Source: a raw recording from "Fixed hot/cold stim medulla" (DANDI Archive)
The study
The authors image calcium in live larval zebrafish while the water flowing past them is warmed and cooled, to ask how neurons of the medulla represent hot and cold stimuli.

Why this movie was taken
It is one of many optical planes recorded one after another, each during its own run of a similar temperature sequence; it was not chosen for what it shows and may be uneventful. Fish 92, 5 days post fertilisation, nac -/-; Elavl3-H2B:GCaMP6s, plane index 0, aimed at the medulla (hindbrain); neighbouring regions may be included. The indicator is in neuronal nuclei: each small spot is a nucleus, brighter when its neuron is active. One grey two-photon panel, 0-1068 s, 171 frames, each a 6.3 s average, so fast events are blurred; 0.893 µm pixels. Main temperature steps (approximate): 24.2 °C at start, 18.6 by 79 s, 24.1 by 105 s, 28.5 by 167 s, 30.9 by 228 s, about 29-31 until 319 s, 17.9 from 414 to 497 s, about 24.9 from 539 to 621 s, about 31 from 661 to 719 s, 25.2 by 804 s, about 18 from 924 to 969 s, 28 by 1005 s, 24.5 by 1051 s, 29.2 at end. Fixed contrast, light smoothing; no motion or bleaching correction, and focus may drift. Orientation may be rotated or mirrored.

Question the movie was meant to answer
Do nuclei in this plane change brightness with water temperature, and if so which, where, and during warming, cooling or steady periods?

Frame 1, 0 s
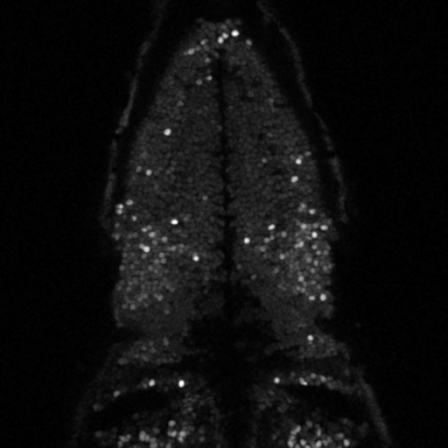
This plane cuts through a larval hindbrain, where thousands of neurons, each marked by its nucleus, flank a dark midline. The tissue narrows to what is probably the caudal medulla. At the broad end, the paired bands and clusters beyond the dark gaps are probably more rostral regions such as cerebellum and tectum, with cell-poor neuropil or ventricle between them.

In other larval zebrafish studies, trigeminal sensory neurons carry skin temperature into the hindbrain, where ON and OFF neurons encode temperature or its rate of change and help drive swimming. Spiking admits calcium, which reaches the nucleus and brightens H2B:GCaMP6s over seconds, so slow responses should survive the 6.3 s averaging better than brief ones. The coming warm and cold steps test for such heat- and cold-sensitive cells.

At about 24 °C, before the main steps, most medullary nuclei are uniformly dim, consistent with low activity. Scattered bright nuclei lie mainly in the lateral medulla toward the broad end, roughly matched on both sides, with a small group at the narrow tip and more in the far rostral clusters. These neurons may be spontaneously or tonically active, or simply express more indicator. One frame cannot separate these, nor show any temperature tuning.

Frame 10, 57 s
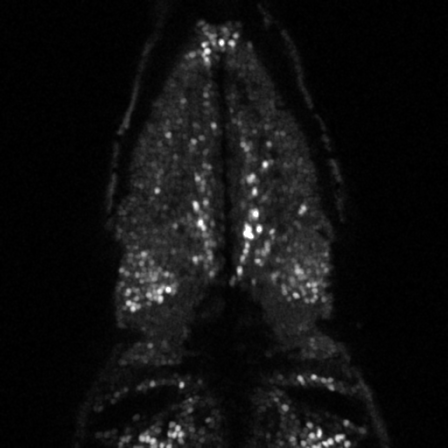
As the water cools toward 18.6 °C, the hindbrain changes which neurons it recruits. From 13 s, paramedian neurons mainly on one side brighten and build through 50 s, with a few opposite joining by 38 s. The caudal-tip group also strengthens. In the lateral medulla, activity moves toward the rostral clusters near the presumed cerebellum while more caudal neighbours dim. Several nuclei bright at 0 s fade, so activity, not just indicator level, made them bright.

By 57 s, paired longitudinal columns flanking the midline light up within one frame. Other hindbrain studies find such stripes of related neurons, some premotor, so this may be a motor command for swimming. The nuclei look smeared and the fine cell lattice is lost, which fits movement but means a focus shift could add to the apparent recruitment.

The slow build-up may reflect cold drive, though spontaneous or turning-related activity could explain its one-sidedness. Repeated cooling must test this.

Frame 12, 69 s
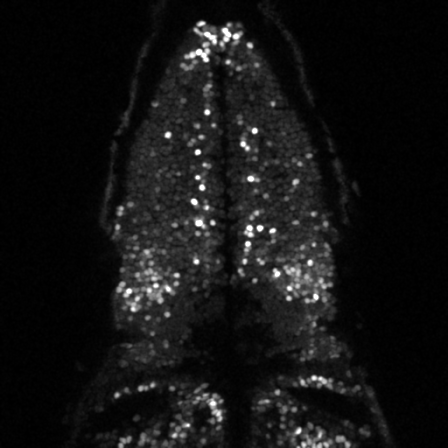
The paramedian recruitment was real: as the cell lattice sharpens again by 63 s, discrete bright nuclei still line both sides of the midline. By 69 s the columns have thinned. Several neurons dim, while others stay bright or strengthen, including a string on the side that was weaker at 57 s. A shared burst followed by slow nuclear calcium decay could explain the fading cells, while the strengthening ones suggest continued firing, though sharper focus contributes to the first step. Activity on both sides weakens the turning-related explanation.

Meanwhile, the caudal-tip group brightens from frame to frame and extends along both flanks. Scattered neurons at the lateral medullary edges join in, as does a medial rostral cluster, mainly on one side. The lateral clusters stay active, with individual members changing.

With the water still cooling, the caudal build-up is a candidate cold response, but swimming-related or arousal drive remains possible. Only its behaviour during rewarming and later cooling can separate these.

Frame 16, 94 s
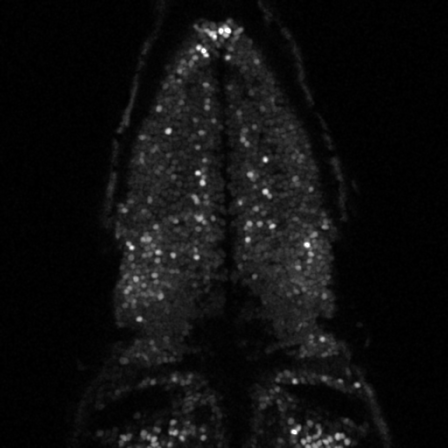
Around the turn from cooling to rewarming, the hindbrain withdraws much of its cold-period activity. The lateral rostral clusters are still strong at 75 s, begin fading on both sides by 82 s, just after the water turns, and are weak by 94 s, as are the medial groups beyond the dark gap. The fade starts while the cell lattice is sharp, so focus alone cannot explain it. A few lateral neurons lying more caudally brighten instead, mainly on one side, partly reversing the shift seen during cooling. These few cells hint at a population that prefers warming, but they are too few to establish one.

The paramedian columns hold through 82 s, then weaken, most sharply by 94 s. Such persistence suggests continued drive rather than one brief burst, although nuclear calcium decays slowly. The caudal-tip group peaks near 82 s and then dims, keeping a bright core, which supports a cold link without excluding arousal. Nuclei shift and some smear at 94 s, so movement or defocus probably exaggerates this last drop and may bring new cells into view.

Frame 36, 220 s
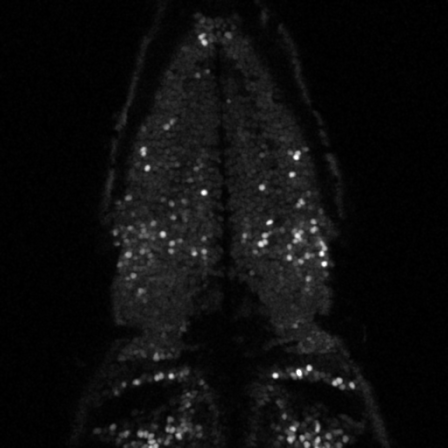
As the water warms past 24 °C toward 31 °C, the medulla passes through brief shared bursts and settles into a sparser, roughly mirror-symmetric active set. At 101-107 s, as rewarming ends, a small paramedian group lights on one side only. The columns and caudal tip are quiet by 113 s and the lateral rostral clusters nearly so at 107 s. The tip then brightens from 119 s to a peak near 132 s, and several cluster neurons return, while the water slips back from about 24 to 23 °C. Both fade once warming begins at about 139 s and the clusters are almost silent by 157 s, so mild cooling or release from warming could drive them.

The paramedian columns flare on both sides at 144, 157 and 182 s, each time for little more than one frame. Smeared nuclei at 138 and 157 s suggest swimming or struggling, and a depth shift may add cells.

From 163-176 s, matched lateral neurons on both sides brighten. They dip at 201-207 s, when the water is coolest in this stretch, and many are bright again at 220 s. These are candidate warm-responsive cells. The band beyond the gap fluctuates throughout, so its link to heat is uncertain.

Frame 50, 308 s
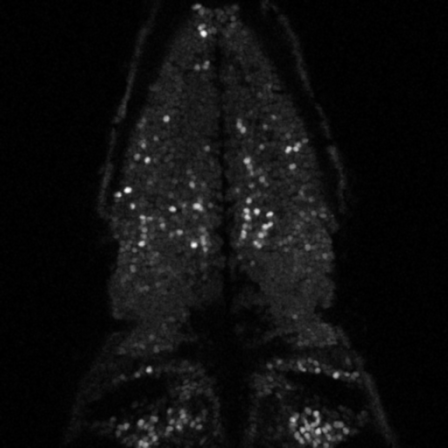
While the water holds near 29-31 °C, the medulla fires its paramedian columns in brief episodes rather than continuously. They light on both sides at 232, 251, 283-289 and 308 s and dim between, so the clearest bursts come at multiples of about 19 s and last only a frame or two. Some columns lit during cooling too, so this ensemble probably reflects swim or arousal drive, which heat may promote but does not simply set. Smeared nuclei at 251 and 283 s fit movement, while the 232 and 308 s bursts occur with the lattice largely sharp, so they are not just refocusing.

The dense lateral clusters, bright on both sides through 239 s, thin by 251 s, almost emptying on one side. The water slips from about 31 to 29 °C over this time, but the clusters stay sparse as it climbs back, so many of these neurons probably signal warming or adapt to heat, although a depth change could contribute. Smaller, more caudal lateral groups on both sides and a medial string on one side persist, making them better candidates for sustained heat coding, if cooling silences them.

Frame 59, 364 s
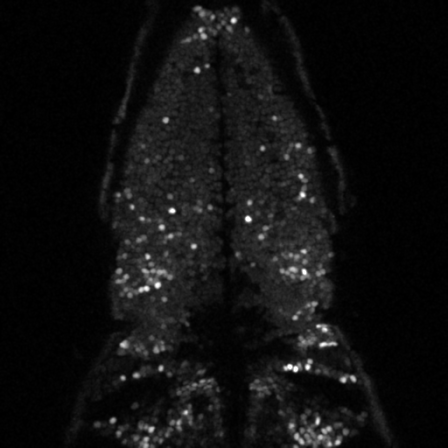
As the water cools from about 30 °C, the medulla again recruits its lateral rostral clusters. A few neurons on one side brighten by 339 s, matching cells opposite join by 346-352 s, and both clusters are filling by 364 s, along with tissue bordering the gap. The cell lattice is sharp, so focus is an unlikely cause. The same region was active in the first cooling, making these neurons strong cold-side candidates. They start at about 27-28 °C, which suggests they signal falling temperature more than absolute cold.

The caudal tip fluctuates and has gained little by 364 s, so it lags the clusters. The paramedian columns dim at 314 s but fire once more on both sides at 320 s, just as cooling begins, with smearing that fits movement. No further shared burst appears through 364 s, so falling temperature may have ended the drive that heat promoted.

Several caudal lateral neurons bright in the heat dim by 346 s, mainly on one side, as expected of heat coding. Others persist or brighten, so that group is mixed.

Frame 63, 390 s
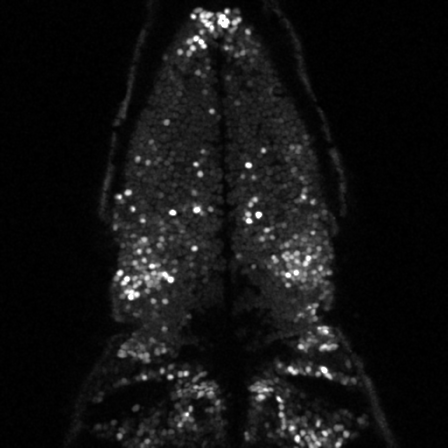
As cooling continues toward 18 °C, the medulla deepens its cold-period response by strengthening active neurons and adding new ones. The lateral rostral clusters brighten steadily on both sides, jumping most on one side by 377 s, and by 390 s extend into tissue just caudal to them. Nuclei stay sharp and nearly in place, so focus change is unlikely to explain this. The staggered recruitment suggests neurons with different thresholds, or integration of cold input, though slow nuclear calcium also accumulates. Growth while temperature is still falling fits both rate and absolute-cold coding, so my 364 s preference for rate was premature; the coming cold hold should separate them.

The caudal tip intensifies sharply from 383 s and spreads along both flanks while the paramedian columns stay mostly silent, strengthening its cold link. Only scattered paramedian neurons join, at roughly matched levels on both sides, perhaps a distinct cold-driven subset. Several caudal lateral neurons keep dimming on one side, as heat-preferring cells should, while a pair at the opposite edge brightens.

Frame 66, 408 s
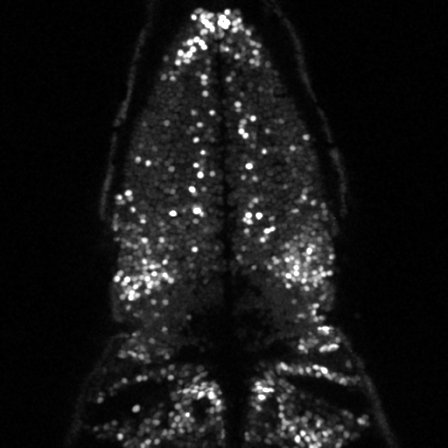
As the water nears the cold plateau, the medulla adds its paramedian neurons to the cold-period response. From 396 s, discrete nuclei beside the midline brighten on both sides, including several just rostral to the caudal tip, and by 408 s they form sparse strings along much of the medulla. Cells stay sharp and in place, so this is recruitment, not refocusing. The build-up over three frames, unlike the abrupt 57 s event, suggests mounting drive or repeated firing, probably premotor or arousal-related, though slow nuclear calcium also smooths it.

The columns thus join well after the tip and lateral clusters, so my 390 s separation holds for onset but not for the whole response. Similar late recruitment in the first cooling suggests that strong cooling promotes this ensemble, which is not cold-specific because it also fired in heat.

The tip's flanks keep filling in. The lateral clusters gain cells through 402 s, then mostly hold, perhaps approaching a plateau. Medial groups beyond the gap also brighten.

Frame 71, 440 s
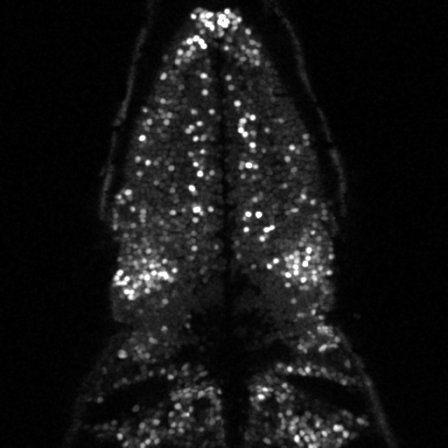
As the water settles at about 18 °C, the medulla splits into neurons that hold their cold-period response and others that relax. The caudal tip stays strong through 440 s, while its flanks thin, one more than the other. Both lateral rostral clusters keep nearly all their active neurons through 440 s, but dimmer neighbours just caudal to them fade, clearest on one side. Firing that lasts at least 25 s into steady cold suggests the clusters carry more than a falling-temperature signal, although slow nuclear calcium stretches their response.

Beyond the gap, the band and the paired medial groups rise to a peak at about 415-421 s and then dim progressively, the medial groups losing about half their brightness by 440 s. That timing fits a response to cooling itself rather than to cold, though arousal could also contribute.

The paramedian strings largely persist, so their drive is now sustained rather than episodic. From 421 s, scattered lateral neurons in the caudal half of the medulla join, mainly on one side by 440 s. They may integrate cold slowly or fire spontaneously, and a slight depth change could contribute.

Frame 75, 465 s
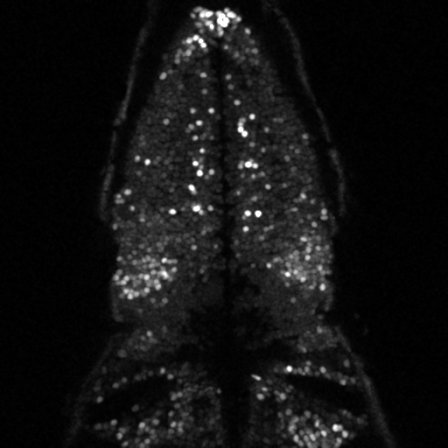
During the hold near 18 °C, the medulla's cold response partly adapts. Both lateral rostral clusters dim progressively from 446 s, losing about two-fifths of their signal above rest by 465 s, somewhat more on one side. Nearly every member nevertheless stays above its resting level. Nuclei stay sharp and nearly in place, so firing is probably declining, through adaptation or because part of the drive signals falling temperature, while a sustained component tracks the cold. Several neurons at the clusters' medial edges fade too.

The caudal tip keeps its bright core while its flanks thin, more on one side, making the core the best candidate here for sustained cold coding.

Paramedian neurons diverge: many hold, a trio near one lateral cluster fades after 446 s, and one neuron on the opposite side brightens by 452 s and stays bright. A uniform loss of drive cannot explain this. The scattered lateral neurons in the caudal half mostly quieten by 452 s, arguing against slow cold integration and favouring a transient burst.

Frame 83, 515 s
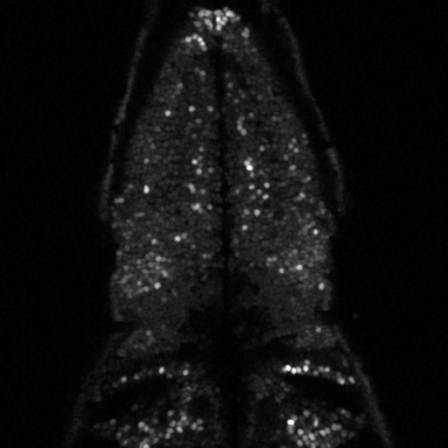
As the cold hold ends and the water rewarms, the medulla releases most of its cold-period activity. Both lateral rostral clusters stay active through 496 s, with cells holding typically about half of their peak response, then fade together by 509 s and further by 515 s. More than a minute of firing at steady cold, followed by loss on rewarming, indicates that these neurons probably combine falling-temperature and absolute-cold signals.

The paramedian strings also hold through 496 s, then weaken, most clearly by 515 s, suggesting that cold helped maintain their drive. The caudal tip dims but remains bright, perhaps because the water is still cool or nuclear calcium clears slowly.

Meanwhile, scattered lateral and paramedian neurons brighten, some before rewarming (490-496 s) and others by 509-515 s, including a few paramedian cells on the side and near the level of the group that lit during the first rewarming. Only the later ones are candidate warming-responsive cells. Altered nuclear shapes at 515 s suggest a slight depth shift that may exaggerate the final changes, though the clusters were already fading.

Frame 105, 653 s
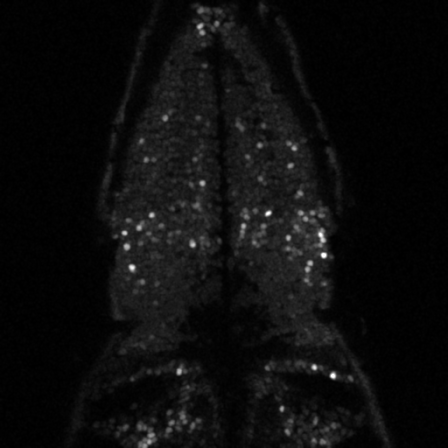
At steady, near-neutral temperature the medulla falls quiet, then recruits a different population as the water heats. A paramedian group on one side lights at 521 s, while rewarming continues, as during the first rewarming, and fades by 534 s. The paramedian strings and lateral rostral clusters are largely silent by 540 s and stay so through 609 s, confirming that the cold drive has ended. A few lateral neurons in the caudal half flare on one side at 578-584 s and mostly fade by 609 s, probably spontaneously.

Heating brings modest brightening by 634-641 s. By 653 s, many neurons light on both sides, mostly just caudal to the cold clusters, along with a medial string on one side. The first warming engaged this region too, strengthening the case for separate heat and cold channels. Warming rate and heat itself remain inseparable until the hold, and smearing at 647 s may add cells.

The caudal tip dips at 528 s, as rewarming ends, then brightens again by 540-553 s at a steady 25 °C, so this is renewed firing rather than slow calcium clearance. One of its strongest neurons was dim in cold but also bright near 23 °C at 132 s, so it differs from the cold-driven core. The tip starts fading by 609 s, before heating, so heat cannot be the only cause.

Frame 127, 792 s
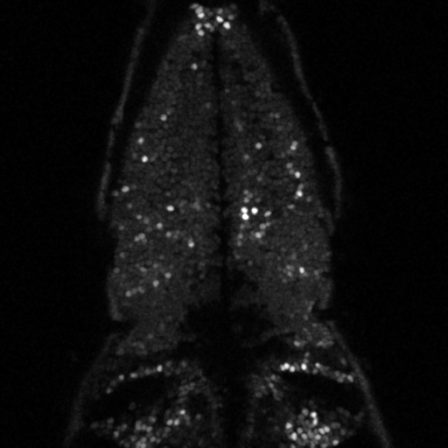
During the second hot step, the medulla mounts a strong but adapting heat response. The lateral clusters just caudal to the cold-responsive region are dense on both sides by 678 s, stronger on one. That side has thinned by 697 s while the water is still near 31 °C, the other lingers to about 710 s, and both are sparser by 722 s. This second occurrence supports a warming-driven population that adapts to steady heat, with slow nuclear calcium probably delaying its peak.

The paramedian neurons run on a different schedule. They flare briefly on both sides at 666, 685, 704, 722 and 741 s, about every 19 s, and the bursts outlast the lateral peak. Smearing in several of these frames fits rhythmic swimming, which may also exaggerate the bursts. Medial neurons on both sides of the rostral medulla stay raised through the hold and fade by about 792 s as the water cools below 28 °C, so heat probably sustains them directly or through motor drive.

As the water cools, the caudal tip rebuilds to a peak near 779 s, which fits release from heat suppression or falling-temperature drive. A few neurons also appear in the cold-cluster region, at about 26 °C. A separate paramedian trio, active in earlier cooling, is bright by 792 s.

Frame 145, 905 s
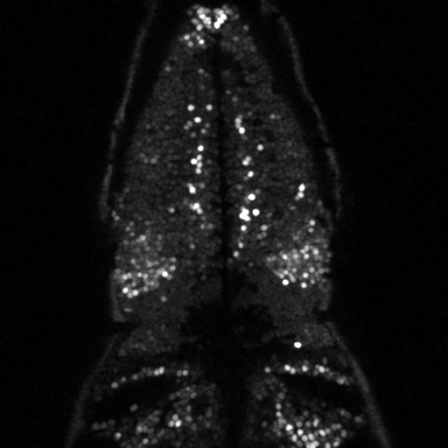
Cooling has recruited the medulla's cold-period ensemble for a third time, and in a similar order. At 798-804 s, as the first stage of cooling reaches about 25 °C, the medial groups and band beyond the gap flare and then fade, as expected of cells that signal cooling. The lateral rostral clusters are only weakly active through 854 s. They begin to fill by 867 s on one side, are clear on both by 886 s and dense by 905 s, with nuclei sharp and in place. This repeatability makes chance activity or refocusing unlikely and strongly supports cold-related drive, though rate and absolute cold are mixed until the hold.

At 817-836 s, near a steady 25 °C, lateral and paramedian neurons on one side and the neighbouring tip flank fire in a burst, so one-sided activity can arise without a large thermal step. The paramedian columns otherwise stay almost silent through 886 s, then light on both sides by 898-905 s. They probably need stronger cold input, or belong to a premotor or arousal network engaged once cooling is deep. The trio bright at 792 s goes dark, partly returns with the 829 s burst and rejoins with the columns, so it also fires independently.

The caudal tip dips at 810-817 s before rising beyond its earlier brightness, so release from heat suppression alone cannot explain it.

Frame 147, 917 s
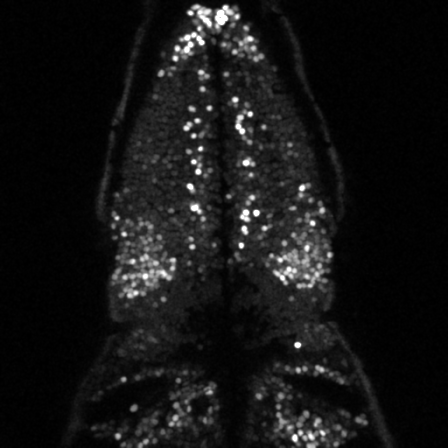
As the water nears 18 °C, the medulla deepens its cold response by recruiting neighbours of already active neurons. The caudal tip intensifies and fills both flanks by 917 s, as it did in the second cooling, with one side leading at 911 s. Both lateral clusters become denser and extend caudally. Nuclei stay sharp and in place, so rising cold drive, smoothed by slow nuclear calcium, is the likeliest cause.

That caudal extension reaches territory that lit during warming, so my separate heat and cold channels probably overlap in space. Whether individual neurons answer both is not resolved here.

The paramedian ensemble changes membership rather than simply growing. Neurons just rostral to the tip brighten over both frames, on both sides, while several mid-column cells on one side fade, one largely lost by 917 s. The initial members may be adapting as later ones cross threshold, though a small depth change could contribute. Beyond the gap, the paired medial groups brighten alongside the clusters, while the band dims slightly on one side, so the medial groups follow this cooling more faithfully than the band.

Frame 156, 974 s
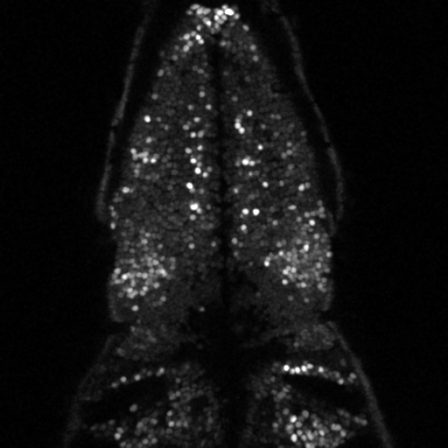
As the water holds near 18 °C, the medulla's cold response partly adapts while a sustained core keeps firing. Both lateral rostral clusters stay dense through 942 s, then thin by 955-974 s without going dark, repeating the mixed rate and steady-cold signal of the second hold. The caudal tip keeps its core while its flanks fade, one more than the other. Most paramedian neurons on one side persist, but opposite them the string's rostral members weaken, so adaptation differs between cells.

Scattered lateral neurons in the caudal half fire on one side at 930-942 s and mostly fade by 955 s; a group opposite lights by 967 s. Both start before rewarming shows, so warming cannot have triggered them. Some of the later group match cells that flared in the second hold, so prolonged cold may promote these bursts, making my 465 s dismissal of cold too firm, though similar flares also occurred at neutral temperature.

Beyond the gap, the paired medial groups dim steadily once cooling has ended, just as they did in the second hold, which fits a cooling-rate response. The band stays raised on one side only, so arousal or other drive is likelier there. Slight refocusing may contribute to the clearer cell lattice.

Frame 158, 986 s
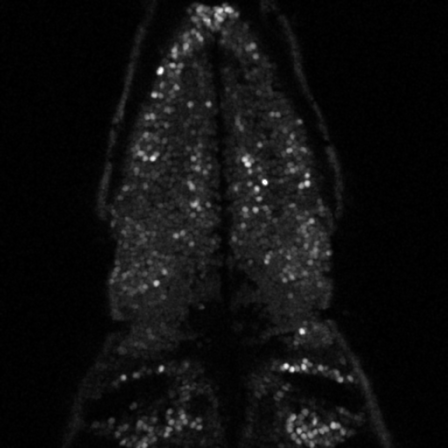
As the water rewarms from 18 °C, the medulla shuts down its cold response for a third time. Both lateral rostral clusters dim slightly by 980 s and drop sharply by 986 s, probably while the water is still only in the low 20s. Loss of cold drive, or active inhibition by warming, could stop their firing, with the remaining glow reflecting slow calcium clearance. The caudal tip dims more modestly, again outlasting the clusters.

Most paramedian neurons fade on both sides, but one on a single side strengthens by 980 s and a few beside it join by 986 s, so the ensemble does not simply lose a shared input. Lateral neurons in the caudal half brighten on one side by 980 s, and others along the opposite flank near the tip by 986 s. Similar cells lit at the previous rewarming, making them candidates for early warming responses, though such bursts also occurred in cold. Distorted nuclei at 986 s suggest a depth shift that may exaggerate the last step, but dimming had already begun.

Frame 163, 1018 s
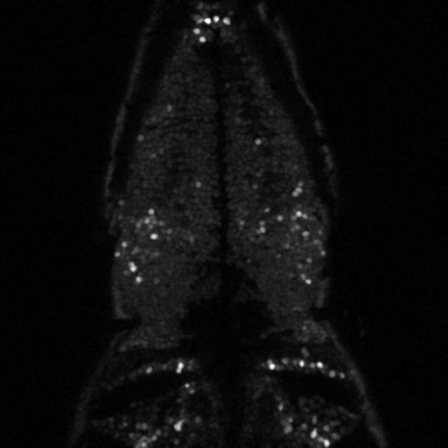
Rapid rewarming hands activity in the medulla from cold-driven cells to a sparser lateral population. The lateral rostral clusters are nearly silent by 999 s, while lateral neurons in the caudal half keep firing. Paramedian cells fire mainly on one side at 993-999 s. Several occupy the positions of cells that lit on the same side in the two earlier rewarmings, so they may signal warming out of the cold, or a biased motor command. A rostral paramedian string flares at 1005 s, as the water reaches 28 °C, and fades by 1011 s, perhaps a brief warming or motor burst.

Lateral neurons then light on both sides by 1011 s and strengthen by 1018 s, mostly near the territory engaged in earlier warming. The water is now holding near 28 °C, so delayed recruitment and slow nuclear calcium could explain a heat response here, although some cells lie within cold-cluster territory. The changed lattice at 1011-1018 s points to a depth shift that may add or hide cells.

The caudal tip thins from a dense group to a few very bright neurons, which stay bright through the warmth. At least one sits where a neuron fired at 23-25 °C and was dim in cold, so these are probably not the cold core, which has gone dark.

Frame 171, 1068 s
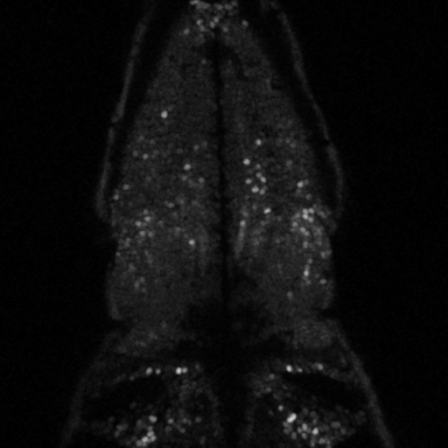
The medulla cycles through lateral and paramedian activity as the water cools to about 24.5 °C and rewarms toward 29 °C. Lateral neurons, mainly in the earlier warm-recruited territory, become dense on one side by 1037 s and stay so at 1043 s, with weaker partners opposite. The denser side fades by 1049 s and is sparse by 1062 s. Slow heat responses or falling-temperature drive could explain this, and a depth shift between 1024 and 1037 s may add cells.

With rewarming, a mid-medullary group beside the midline lights on one side by 1062 s, and the lateral cluster there strengthens by 1068 s, consistent with warming drive. Several of the medial cells match positions that lit on the same side in earlier rewarmings. Paired longitudinal streaks flank the midline at 1068 s amid distorted tissue, as at 57 s, so swimming is plausible.

The caudal tip again shows many moderately bright neurons by 1037 s, so its thinning at 1018 s was probably partly a depth change. Overall, the lateral rostral cold response remains the best-supported tuning, having recurred in three coolings.

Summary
The medulla probably receives skin-temperature signals from trigeminal neurons and distributes them to separate, overlapping populations, whose calcium brightens H2B:GCaMP6s. Paired lateral rostral clusters filled during all three coolings (by 57-75, 339-408 and 867-917 s). They thinned but stayed active near 18 °C, many cells at about half their peak, then shut down on rewarming (82-107, 509-528 and 986-999 s), so they probably combine falling-temperature and cold signals. Medial groups beyond the gap also rose in each cooling but faded after about 421 and 930 s in steady cold, which fits a response to cooling itself. Lateral neurons just caudal to the cold clusters lit during warming (163-239 and 641-697 s) and many thinned in steady heat by 251 and 722 s, suggesting warming drive with adaptation. A smaller set, including medial rostral and more caudal lateral neurons, stayed raised through both hot holds and quietened as the water cooled.

Paramedian columns joined late in deep cooling (396-408 and 898-905 s) and held, but in heat some fired brief bursts, about every 19 s at 666-741 s, so they look premotor or arousal-related rather than thermal. The caudal tip rose with each cooling, including a slight one at 119-132 s, and was mostly low in heat. It also fired at a steady 25 °C (540-603 s), partly through different neurons.

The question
Yes for cold, partly for heat. Many nuclei change with temperature. Cold-related activity is clearest: both lateral rostral clusters are bright at 465 and 905 s and nearly silent at 308 s, with sharp nuclei during recruitment. They start during cooling and persist through steady cold, and two neighbouring planes of this fish show the same. The whole tissue is about a fifth brighter at 18 °C than at 28 °C, far too little to explain this. Warm-related activity lies mostly just caudal, during warming, but is less certain: neighbouring cells were already active at 24 °C at 0 s, many neurons in that territory lit in deep cold, and tissue shifts coincide with several changes. The paramedian columns are not cleanly tuned; the tip core is cold-related, but other tip neurons are not. Without single-nucleus fits and swimming records, rate, absolute temperature and behaviour cannot be fully separated.

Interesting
1. Of the paramedian neurons measured, about half of those bursting in heat were also active through the cold holds. They fire in brief bursts in heat but continuously in cold, so one network may serve escape from either extreme in two modes. I am fairly confident of the shared positions, but not of cell identity or function, and smearing accompanies several bursts. Tracking cells while recording tail movements, then ablating them, would test this.

2. A small paramedian group on one side lit in each rewarming from cold (101-107, 515-528 and 993-999 s) and again at 1062 s, with several positions repeating. It may signal warming out of the cold, or a biased turn. Confidence is low to moderate, because few cells repeat and one-sided bursts also occurred near 25 °C (823 s). Repeated rewarming at different rates with tail tracking would separate these.

3. Many heat-recruited lateral neurons faded within the hot hold, whereas cold-cluster cells typically kept about half their peak through 496 s, and a few medial and caudal lateral neurons sustained in heat. Adaptation may therefore belong to cell classes rather than to heat as such. Confidence is moderate, since step speeds differed. Equal, longer steps with single-cell fits of rate and absolute temperature would test it.

